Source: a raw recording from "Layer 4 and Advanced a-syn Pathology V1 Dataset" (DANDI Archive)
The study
Alpha-synuclein preformed fibrils, which seed Lewy-like aggregates, were injected into mouse primary visual cortex (V1), and neuronal calcium was imaged there in vivo months later. One group, Thy1-jRGECO1a mice, was imaged at a late stage, 11-13 months after injection.

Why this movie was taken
It is one of many recordings collected to follow V1 activity, and was not chosen for what it shows. It shows live mouse 1163 at 11 months; the file does not say whether it received fibrils or was a control. The run is labelled DG, read as drifting gratings; stimulus times are not stored. Two-photon imaging of jRGECO1a, a red calcium indicator in excitatory neurons that brightens when they fire; it does not label aggregates. Left: fluorescence, fixed contrast. Right: same field, rise above each pixel's 30th percentile (dF/F), black 0% to white +57%; fine speckle is noise and embossed edges are tissue motion. The clip is an excerpt (raw frames 886-1485 of 1500, 10 Hz), four raw frames averaged per frame, 0.4 s apart, 0 to 59.6 s, rigidly aligned and smoothed in space and time, so brief events are blurred. Bleaching not corrected. Spatial scale not recorded; orientation may be rotated or mirrored.

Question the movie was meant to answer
What calcium activity, if any, do V1 excitatory neurons show during a visual stimulation run at this late time point, and where and when in the field?

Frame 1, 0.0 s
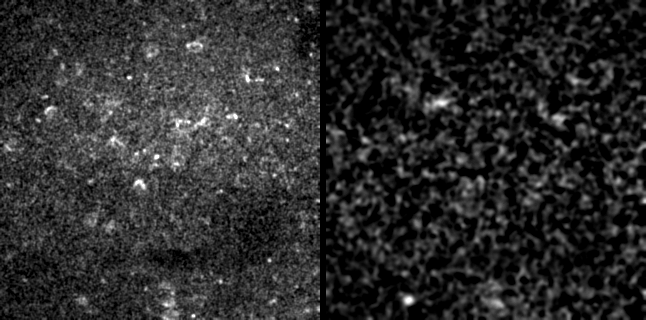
The field is a patch of primary visual cortex in a live, aged mouse, where excitatory neurons carry jRGECO1a in their cell bodies and in the surrounding neuropil of dendrites and axons. When such a neuron spikes, voltage-gated channels admit calcium, the indicator binds it and brightens within tens of milliseconds, then dims as pumps and buffers clear the calcium; in Thy1-jRGECO1a mice half the signal is gone 110-180 ms after a visual response [PMC6181368], so a signal lasting seconds implies continued spiking. V1 neurons typically prefer particular grating orientations and directions, so a drifting-grating run should recruit sparse, changing subsets of cells. The recording asks how much of that activity remains at 11 months; whether this animal received fibrils is unknown.

At this moment the network is mostly quiet. A few somata show as rings or crescents, consistent with indicator kept out of the nucleus, amid dim neuropil. Small, very bright puncta are probably indicator accumulated in lysosomes, where it no longer responds to calcium [PMC4846379], or age-related lipofuscin; they do not mark synuclein aggregates or firing. The darker region probably lies under a blood vessel. In dF/F, a compact spot near one edge and an elongated patch among the upper cells exceed the speckle, so one or two cells or processes may hold raised calcium, but a single frame cannot separate a transient from noise or motion.

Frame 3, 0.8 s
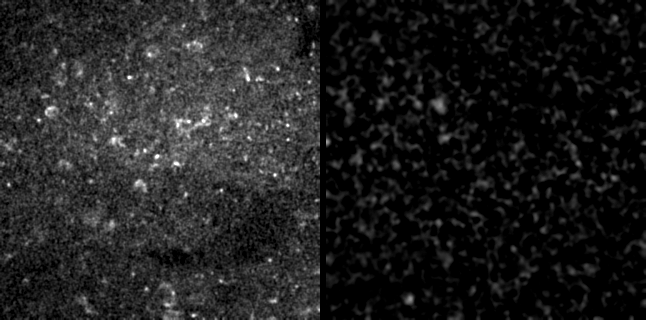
The few local signals are fading, as expected if a cell or two fired just before the clip and is now falling silent. The compact spot near the edge coincides with a faint soma. It stays bright at 0.4 s, has halved by 0.8 s and is gone by 1.2 s, a fall stretched by the averaging of frames. The patch among the upper cells also persists while dimming and becoming rounder, so it is probably a cell or local neuropil with residual calcium, not noise. No new cell clearly turns on.

The whole dF/F field darkens together as the local signals fade. The bright puncta, which should not respond to calcium and so report focus, keep their pattern, so the shared fall is more likely a drop in neuropil calcium than a shift in depth. Apparent changes in the outlines of dim somata are no larger than expected from noise. A third patch, which disappears over a cluster of bright puncta, remains ambiguous because a punctum there changes too. Without stimulus times, neither fading signal can be tied to a grating.

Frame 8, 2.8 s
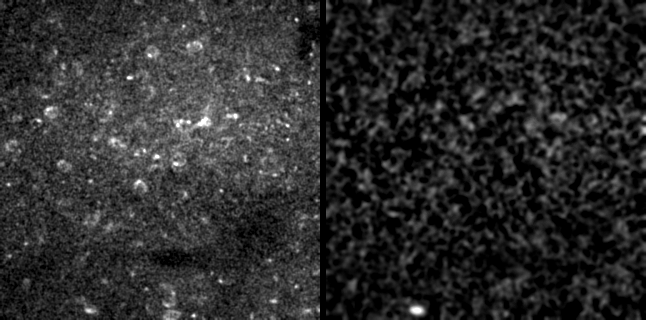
One excitatory neuron near the field edge has probably fired a burst. Its crescent of cytoplasmic jRGECO1a brightens abruptly, mostly between 1.2 and 1.6 s, reaching the top of the dF/F scale, holds through 2.4 s and is only slightly smaller at 2.8 s. A plateau of more than a second far outlasts the indicator's own decay, so the cell probably spiked repeatedly, although saturation and averaging hide the peak. It is the neighbour of the soma that was fading at the start: the first outline dims as the crescent brightens. A bright structure moving into focus is less likely, since nothing nearby jumps as strongly.

From 1.6 s the rest of the field climbs slowly and weakly, most clearly in the upper-central neuropil at 2.8 s. The bright puncta keep their pattern meanwhile, which favours shared input raising calcium in dendrites and axons over a drift in depth. Within the brightest central cluster, a triangular soma also begins to brighten from 2.0 s, a small rise that could be its first spikes.

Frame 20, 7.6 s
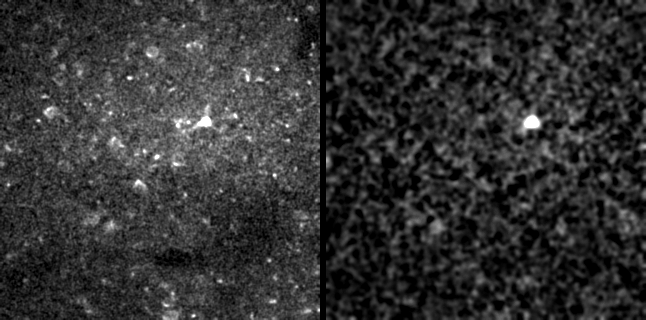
Excitatory neurons are firing a few at a time rather than together, the sparse pattern expected of V1, although no event can be tied to a grating. The edge neuron's calcium signal is nearly gone by 3.6 s. Two neighbouring somata above the vessel-like region then brighten clearly, peaking at about 4.0 s just after a broad rise of the neuropil, and soon fade. Another soma left of centre starts at 3.6 s, is strong from 4.8 to 5.2 s and is back to baseline by 6.8 s, which fits a burst of about two seconds. A small cell in an upper corner flashes briefly around 6.8 s.

The triangular cell with a process, probably a pyramidal neuron with a proximal dendrite, is active for most of this time. Its calcium signal is clear by 3.6 s, strengthens to a first peak near 5.6 s, dips at 6.4 s and reaches the top of the dF/F scale by 7.2 to 7.6 s, suggesting sustained firing with two surges. The broad neuropil rise returns at about 7.6 s, roughly 4 s after the previous one. The bright puncta do not change with it, so calcium explains it better than motion.

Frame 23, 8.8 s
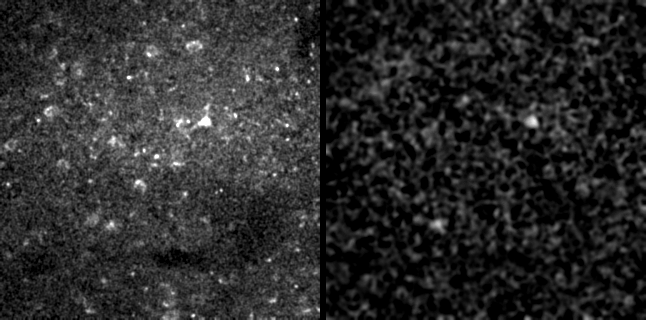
The triangular, probably pyramidal, neuron is winding down its burst. Its dF/F signal stays saturated at 8.0 s but covers less of the soma, drops below saturation at 8.4 s and is weaker again at 8.8 s. This decline takes more than a second, far longer than the 110-180 ms half-decay of jRGECO1a in these mice [PMC6181368], so firing probably tapers off rather than stopping at once. The bright puncta hold their pattern, giving no sign that a depth shift causes the fall. The cell remains among the brightest in raw fluorescence as its dF/F falls, which suggests a bright baseline, perhaps from high jRGECO1a expression; resting calcium cannot be read from this.

A second soma, above the dark vessel-like region and already active near 4 s, carries a clear signal throughout that climbs to a peak around 8.4 s, probably moderate firing. Its rise runs against the falling triangular cell and a fading neuropil, which argues for its own activity. No other soma shows a comparable sustained rise, so activity remains sparse.

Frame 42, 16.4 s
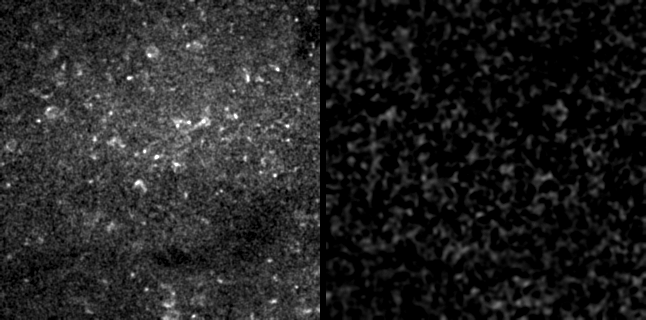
The triangular, probably pyramidal, neuron fires again, probably in a second strong burst. Its calcium signal is low by 10.0 s, recovers modestly at 10.8 to 11.2 s, is absent at 12.0 to 12.4 s, then saturates the dF/F scale from 13.2 to 14.0 s and is lost by 15.2 s. The edge neuron, the crescent first seen at 1.6 s, joins it: it is weakly raised at 10.8 s and strongly from 13.2 to 14.4 s, while a soma in the neighbouring cluster peaks near 14.4 s. Shared input could recruit these cells together, but so could chance. The dark patch beside the triangular soma at 14.0 s hints at slight local motion, although the bright puncta elsewhere keep their pattern. Two bursts about 6 s apart cannot establish a grating response.

The arch-shaped soma below the centre gives a small signal at 15.6 to 16.0 s. By 16.4 s no soma holds a clear transient and the neuropil is also falling. The triangular soma returns to its resting brightness, so only its body and thin process remain outlined, as expected once calcium has been cleared.

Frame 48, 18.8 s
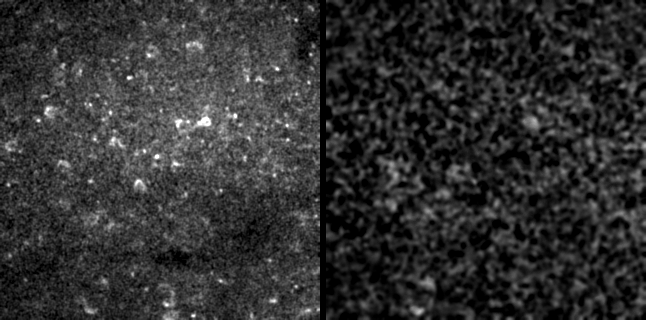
Two neurons near the field edge, beyond the vessel-like region, are probably firing in turn while the rest of the patch stays quiet. One soma in the small cluster there carries a modest calcium signal at 16.8 s that weakens by 17.2 s. The crescent-shaped edge neuron then rises at 17.6 s, peaks around 18.0 s, holds at 18.4 s and is fading at 18.8 s, which fits another short burst, about 4 s after its last one. Its crescent also becomes clearer in raw fluorescence, as calcium entry would produce, and the rise starts before the field-wide change.

From 18.0 s, dF/F climbs almost everywhere, strongly by 18.8 s. The rise is weaker over the dark vessel-like region than in tissue, and the bright puncta keep their pattern and gain no contrast, so shared input raising calcium in dendrites and axons is the best explanation; in other mice, V1 neuropil responds more reliably to moving gratings than single somata do [PMC5519560]. The triangular cell rises modestly above this background from 18.0 s, so it may be firing weakly too.

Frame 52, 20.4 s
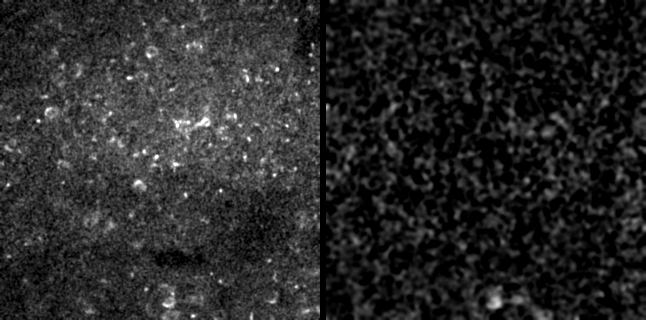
The patch passes through a moment of shared activity, then goes quiet except for a pair of neurons beyond the vessel-like region. The broad neuropil rise peaks at 19.2 to 19.6 s, about 9% above the usual level and the largest so far. Several separate cells or processes stand out above it together: a soma beyond the vessel-like region, a spot at the upper left, a soma above the vessel-like region, a cell near a corner, and patches at and around both ends of the triangular neuron's process. The bright puncta do not change in step, so common synaptic drive is more likely than tissue motion. A thin streak running to the field's edge at 19.2 s may be a process in the plane, although brief in-plane motion could also draw it.

Nearly all of this is gone by 20.4 s. The soma beyond the vessel-like region peaks at 19.2 s, weakens by 19.6 s and is lost by 20.0 s. One of the pair brightens at 20.0 s and strongly by 20.4 s, with a weaker rise in its neighbour. This rise runs against a falling field, which favours real calcium entry.

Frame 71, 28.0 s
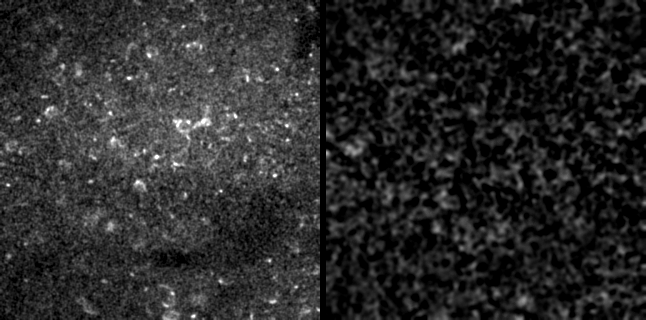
The excitatory neurons go on firing in small, changing subsets. The pair beyond the vessel-like region has lost its calcium signal by 21.2 s, which supports a short burst. By then the triangular, probably pyramidal, neuron is strongly raised against a darkened field, and its soma fills in. It stays near the top of the dF/F scale until 23.6 s, falls at 24.0 s and has little signal left by 25.6 s. A plateau of over two seconds far outlasts the indicator's decay and so implies sustained firing. This third strong event, after those at 7.6 and 14.0 s, hints at recurring drive, visual or intrinsic, but without stimulus times this stays a guess.

Other neurons take turns: a ring-shaped soma on the left, below the brighter left ring, at 22.8 s, one above the vessel-like region at 24.0 s, and the brighter left ring itself at 26.4 to 26.8 s. At the edge, two adjacent cells alternate: the crescent neuron is raised from 20.8 to 23.2 s, its neighbour, the spot seen at the start, takes over at 23.6 to 24.8 s, and the crescent fires again at 26.0 to 27.2 s.

By 28.0 s no strong transient remains and a faint, broad neuropil rise appears. The triangular soma has thinned simply by returning to rest.

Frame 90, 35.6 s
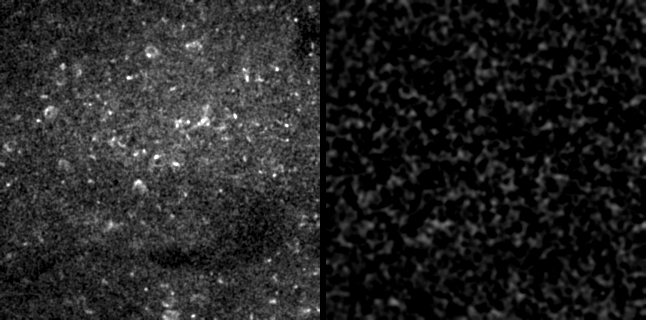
Activity is now concentrated in neurons near the field edge, beyond the vessel-like region, and the patch is quiet again by 35.6 s. The crescent-shaped edge neuron is near the top of the dF/F scale at 29.2 s and almost dark by 30.4 s. At 32.0 s a strong signal appears slightly to one side, in the adjacent soma, while the crescent stays silent. The two have now alternated several times, so they are probably neighbouring neurons active at different moments rather than one cell. One of the paired somata rises modestly at 31.6 to 32.0 s and fades by 33.2 s, and a corner cell is modestly raised at 30.8 and 34.8 s.

An upper ring-shaped soma rises at 33.2 s. Its signal is nearly gone by 34.4 s although the ring stays full, which favours a short calcium transient over refocusing. A broad haze near 31 s and again near 34.4 s falls away by 32.8 and 35.6 s. The bright puncta keep their pattern through it, so shared neuropil calcium is more likely than motion, and the spacing is again a few seconds.

The triangular, probably pyramidal, neuron shows no strong burst, weakening the guess of recurring drive to it.

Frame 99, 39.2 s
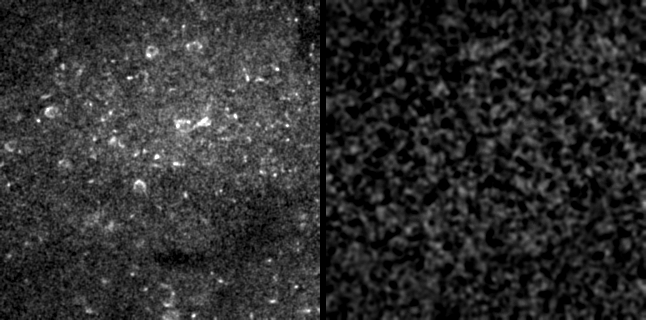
Excitatory neurons keep firing one after another, each briefly. The soma above the vessel-like region, active around 4, 8.4 and 24.0 s, carries a faint signal at 35.6 s, brightens clearly at 36.0 s in raw fluorescence as well as dF/F, and is nearly lost by 36.8 s. The upper ring-shaped soma then rises at 36.8 s, is strong at 37.2 to 37.6 s and weakens stepwise through 38.0 and 38.4 s. Its ring stays visible as the signal falls, so this is probably a burst that tapers off over a second. As it fades, the crescent-shaped edge neuron brightens at 38.0 s, more strongly at 38.4 s, and is gone by 39.2 s, a smaller event than its burst at 29.2 s.

At 39.2 s dF/F rises weakly almost everywhere, with no soma standing out strongly. The bright puncta do not change, and the rise comes about 4 to 5 s after the haze of 34.4 s, so calcium in shared input to the neuropil explains it better than a depth shift. The triangular cell again shows no clear burst.

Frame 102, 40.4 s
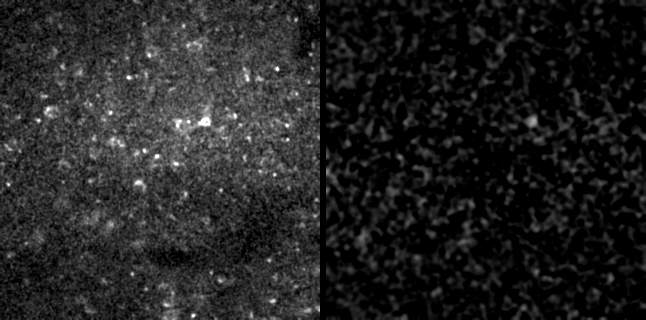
The triangular, probably pyramidal, neuron now carries a modest calcium signal, while the rest of the patch goes quiet. Its soma is barely raised at 39.2 s, emerges in dF/F at 39.6 s, is clearest at 40.0 s and holds at 40.4 s, about half the size of the saturating events at 7.6, 14.0 and 21.6 s. A few spikes, or a weak burst, could produce a signal of this size.

The cell brightens as the field darkens, so it is not simply sharing the broad rise of 39.2 s, which fades over the same interval. In raw fluorescence its soma changes from a slanted shape to a compact, filled one, as calcium entry into the body would produce. Its thin process dims slightly at the same time, so a small local tilt cannot be excluded, but the bright puncta beside it and across the field keep their brightness, which favours firing. The soma above the vessel-like region is only marginally raised at 39.6 to 40.0 s, too weak to call firing.

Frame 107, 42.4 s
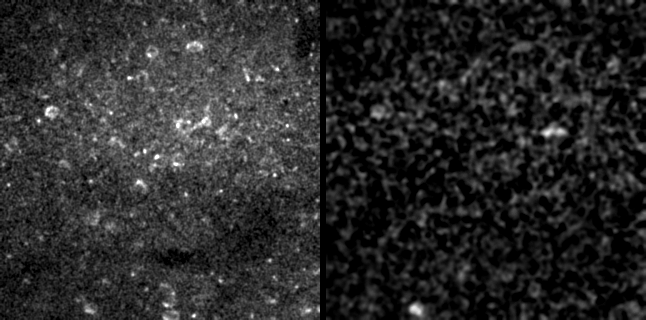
The crescent-shaped neuron near the field edge, beyond the vessel-like region, is probably firing a burst. Its soma is almost quiet at 40.8 s, carries a strong calcium signal by 41.2 s and stays bright through 42.4 s. This abrupt rise starts while the rest of the patch is dark, and the crescent brightens in raw fluorescence, so calcium entry fits better than refocusing. A plateau of more than a second implies continued spiking. It is the same cell that fired at 1.6, 14, 18, 26 and 29 s, several of those bursts spaced by about 4 s.

A second signal emerges beside the triangular cell at 42.0 s and strengthens by 42.4 s. It coincides with a faint soma or process appearing in raw fluorescence, so firing and movement into focus are both possible. A broad rise of the neuropil returns around it while the bright puncta still hold their pattern. The left ring, which fired at 26.4 s, begins to rise from 42.0 s, faster than the haze.

The triangular cell's modest signal declines step by step and is small by 41.2 to 41.6 s, the graded end expected of weak firing near 40 s.

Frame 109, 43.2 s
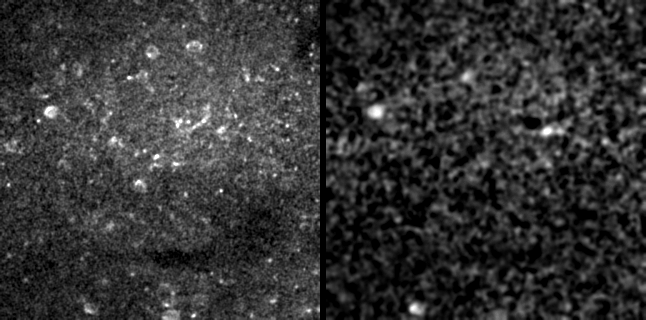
The left ring-shaped neuron, which was also active at 26.4 s, is probably firing a burst. Its calcium signal climbs from moderate at 42.4 s to strong at 42.8 s and reaches the top of the dF/F scale by 43.2 s, while its raw fluorescence brightens and the ring fills into a disc. It looked the same in its burst at 26.4 s, when nothing suggested motion, so firing explains most of the climb.

Several cells are active together. The edge neuron beyond the vessel-like region stays bright for two seconds after its onset, consistent with continued spiking. A faint upper soma or process rises at 42.8 s and is already weaker at 43.2 s, perhaps a brief transient. The neuropil around them climbs too, toward a rise nearly as large as that at 19.2 s, so shared input is plausible.

Focus also begins to change: by 43.2 s the bright puncta depart from their usual pattern. The signal beside the triangular cell persists as its source becomes more compact, but a dark dF/F patch opens next to it and the triangular soma falls below its usual resting brightness. Firing and movement into focus therefore remain unresolved there.

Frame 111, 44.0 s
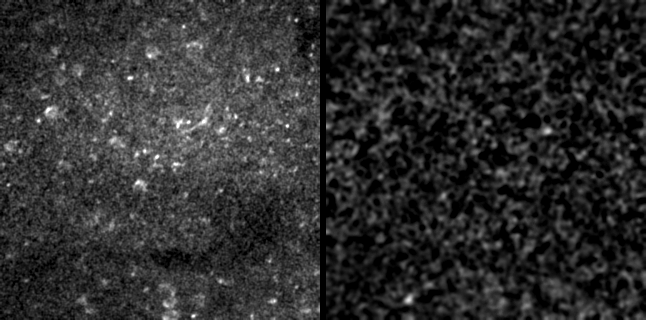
Most active neurons lose their calcium signals within half a second to a second, as one neighbour takes over. The left ring-shaped soma falls from the top of the dF/F scale at 43.2 s by nearly half at 43.6 s and approaches background at 44.0 s. The edge neuron beyond the vessel-like region and the faint upper soma also drop at 43.6 s. The end of firing explains much of this, but the bright puncta depart from their usual pattern more than at any earlier time between 43.2 and 44.0 s, so a real depth shift probably adds to these simultaneous losses.

As the crescent-shaped edge neuron falls silent, its adjacent soma rises at 43.6 s and is clear at 44.0 s, the same hand-over seen near 24 and 32 s, so it probably fires a short burst. The broad neuropil rise peaks around 43.6 s, some 4 s after that of 39.2 s, and is falling at 44.0 s.

The signal beside the triangular cell fades later, staying bright at 43.6 s and weakening by 44.0 s. The triangular soma remains thin and its dark dF/F patch persists, so calcium decay and focus cannot be separated there.

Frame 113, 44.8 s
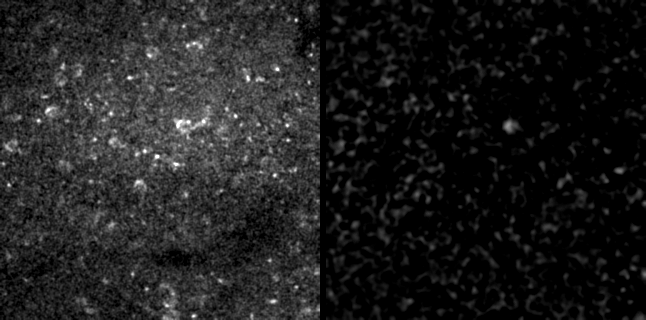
A cell or process at the far end of the triangular neuron's process gains a modest calcium signal as the rest of the patch goes dark. It is at background at 44.0 s, begins to rise at 44.4 s and stands out alone at 44.8 s, well below saturation. The triangular soma itself stays at its lowest brightness and shows no rise. The signal lies beside bright puncta that hold their brightness, and the puncta across the field have returned to their usual pattern, so a few spikes, or calcium entry into a local dendrite, are more likely than a change of focus. One weak event cannot show whether this structure belongs to the triangular cell or to a separate neuron.

The signal on the other side of the triangular cell has weakened by 44.4 s and is gone by 44.8 s. The neighbour of the edge neuron is still raised at 44.4 s and fades by 44.8 s, completing a burst of about a second. The neuropil has dropped about 5% below its usual level, the trough that follows the broad rise.

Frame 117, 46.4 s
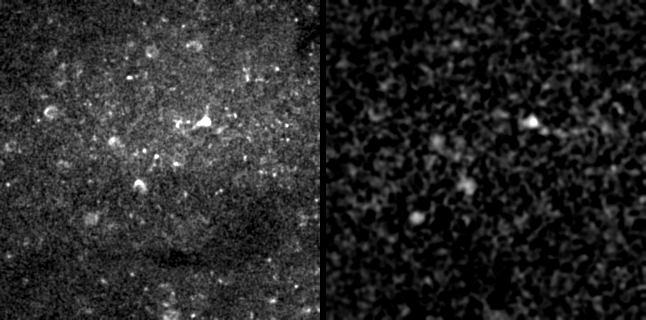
Several excitatory neurons begin firing within about a second of each other. A soma above the vessel-like region is faintly raised at 45.6 s and strong at 46.0 s, the arch-shaped soma below the field's centre rises at 46.0 s and is stronger at 46.4 s, and a third soma left of centre is modestly raised by 46.4 s. The triangular, probably pyramidal, neuron follows, small at 46.0 s and saturated at 46.4 s, its first strong burst since 21 to 24 s. Shared input could recruit them together, and the neuropil climbs as well, about 3 to 4 s after its previous peak. The bright puncta keep their usual pattern throughout, so a depth shift is an unlikely cause, and the filling of the triangular soma is what calcium entry should look like.

The modest signal at 44.8 s, at the far end of the triangular neuron's process, lasts to 45.2 s and is gone by 45.6 s. It is silent while the triangular soma saturates, so the two do not fire as one unit and may be different neurons.

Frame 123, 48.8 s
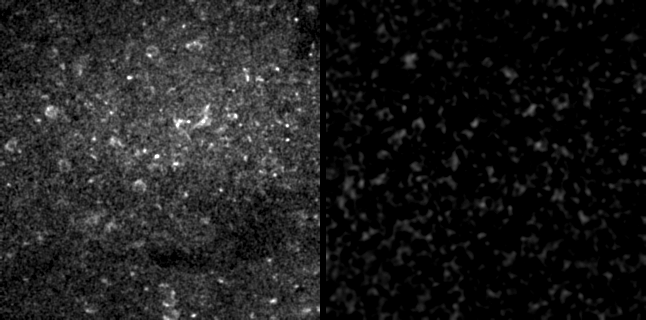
The triangular, probably pyramidal, neuron ends its burst after the other active cells have gone quiet. Its calcium signal saturates dF/F most broadly at 46.8 s, shrinks slightly by 47.2 s, has halved at 47.6 s and is gone at 48.0 s. The bright puncta hold their pattern throughout, so the whole rise and fall probably reflects firing that stops and calcium that is cleared; the soma thins into its process because it has returned to rest. A faint trail beside it at 46.4 to 46.8 s may be a dendrite sharing the calcium rise, but is near the noise.

The three somata that joined at 46.0 to 46.4 s weaken from 46.8 s and mostly fade by 47.6 s, which supports short transients.

A weak streak along the thin process leaving the soma appears at 48.0 s, is clearest at 48.4 s and fades by 49 s, after the soma has gone dark. It could be calcium lingering or entering separately in a proximal dendrite, or another fibre crossing there; slight refocusing cannot be excluded. By 48.8 s dF/F has darkened field-wide as the neuropil reaches a trough, and no clear transient remains.

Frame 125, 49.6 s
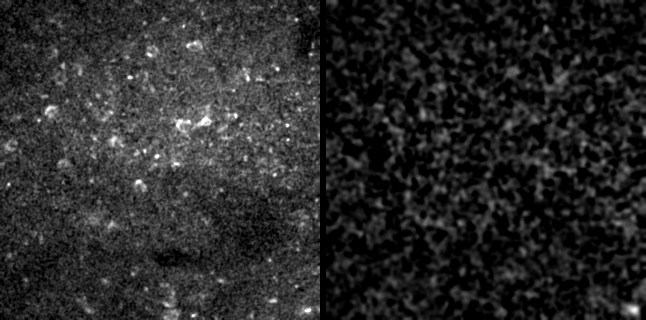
A neuron or process near the field's corner, beyond the vessel-like region, probably begins to fire as the rest of the patch shows only a diffuse rise. Its calcium signal is indistinct from speckle at 49.2 s but close to the top of the dF/F scale by 49.6 s, and the same compact structure brightens in raw fluorescence. It stands far above its surroundings, so calcium entry is likely, but a bright structure moving into focus cannot be excluded until a decay is seen. The same place was active at 30.8 and 34.8 s.

The field-wide dF/F rise is small at 49.2 s and clear by 49.6 s. The bright puncta keep their pattern across it, and it follows the trough of 48.8 s much as earlier rises followed theirs, so shared input raising calcium in the neuropil is the most likely cause. The triangular soma carries no matching signal, so this broad rise alone does not produce its saturating events. The structure at the far end of its process is beginning to rise at 49.6 s.

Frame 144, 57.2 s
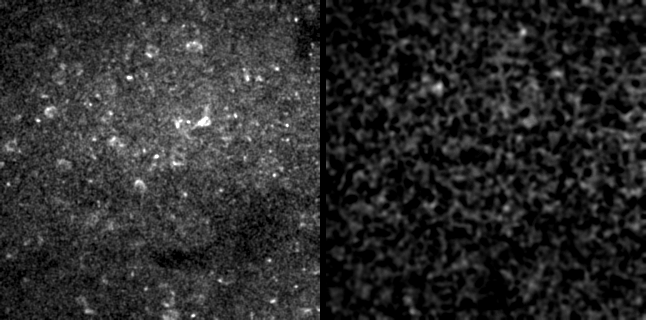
Excitatory neurons keep taking turns with brief calcium signals, and no sustained or shared burst appears. The compact structure near the corner and the far end of the triangular neuron's process peak together at 50.0 s and fade by 50.8 to 51.2 s. The corner structure stays visible in raw fluorescence as it fades, which favours a short calcium transient over movement into focus.

At 50.8 s the lower left ring, active at 22.8 s, rises modestly, as does a spot just beside the triangular cell. Both are nearly gone by 52.0 s, when a cell or process near the lower edge stands out until 52.4 s. A soma above the vessel-like region follows at 52.8 s. The lower left ring then fires more strongly, climbing at 53.6 s to a peak at 54.0 s and fading by 55.2 to 55.6 s.

The triangular, probably pyramidal, neuron rises at 54.4 s, peaks at 54.8 s and is at background by 55.6 s, a moderate event. The bright puncta hold steady, so weak firing is more likely than refocusing.

The neuropil rises again near 54 s and at 57.2 s, when an upper-left spot, possibly a neuron starting to fire, emerges.

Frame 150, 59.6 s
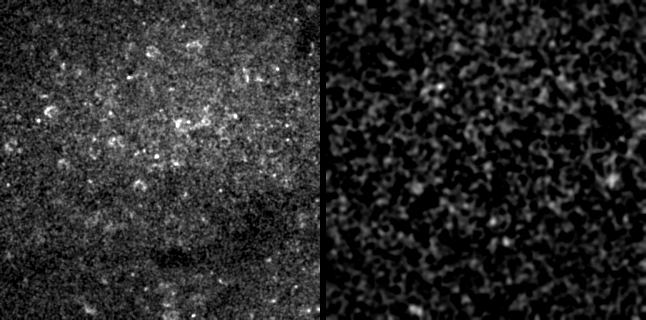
Excitatory neurons are still firing in a small, changing subset as the clip ends. The upper ring-shaped neuron probably fires a short burst: its calcium signal is modest at 58.0 s, peaks around 58.4 s, holds at 58.8 s, is weak by 59.2 s and is gone at 59.6 s. Its ring is already full at 58.0 s and still visible at 59.2 s, so calcium entry and clearance fit better than refocusing. The brighter left ring rises beside it in time, peaking at 58.8 s.

The crescent-shaped edge neuron stays strongly raised from 57.6 to 59.2 s and weakens slightly at 59.6 s, which implies repeated spiking. It again falls on the 4 s rhythm of its earlier bursts. The triangular, probably pyramidal, neuron brightens at 57.6 s and fades by 58.4 s while the bright puncta stay constant, so a weak burst is likely.

The upper-left spot lasts through 58.0 s, nearly disappears, then returns from 59.2 s, without a clear soma. A patch toward the right is uncertain, because the final frame is noisier. Sparse activity and a slowly pulsing neuropil therefore persist at 11 months; no single event can be tied to a known grating, or to pathology.

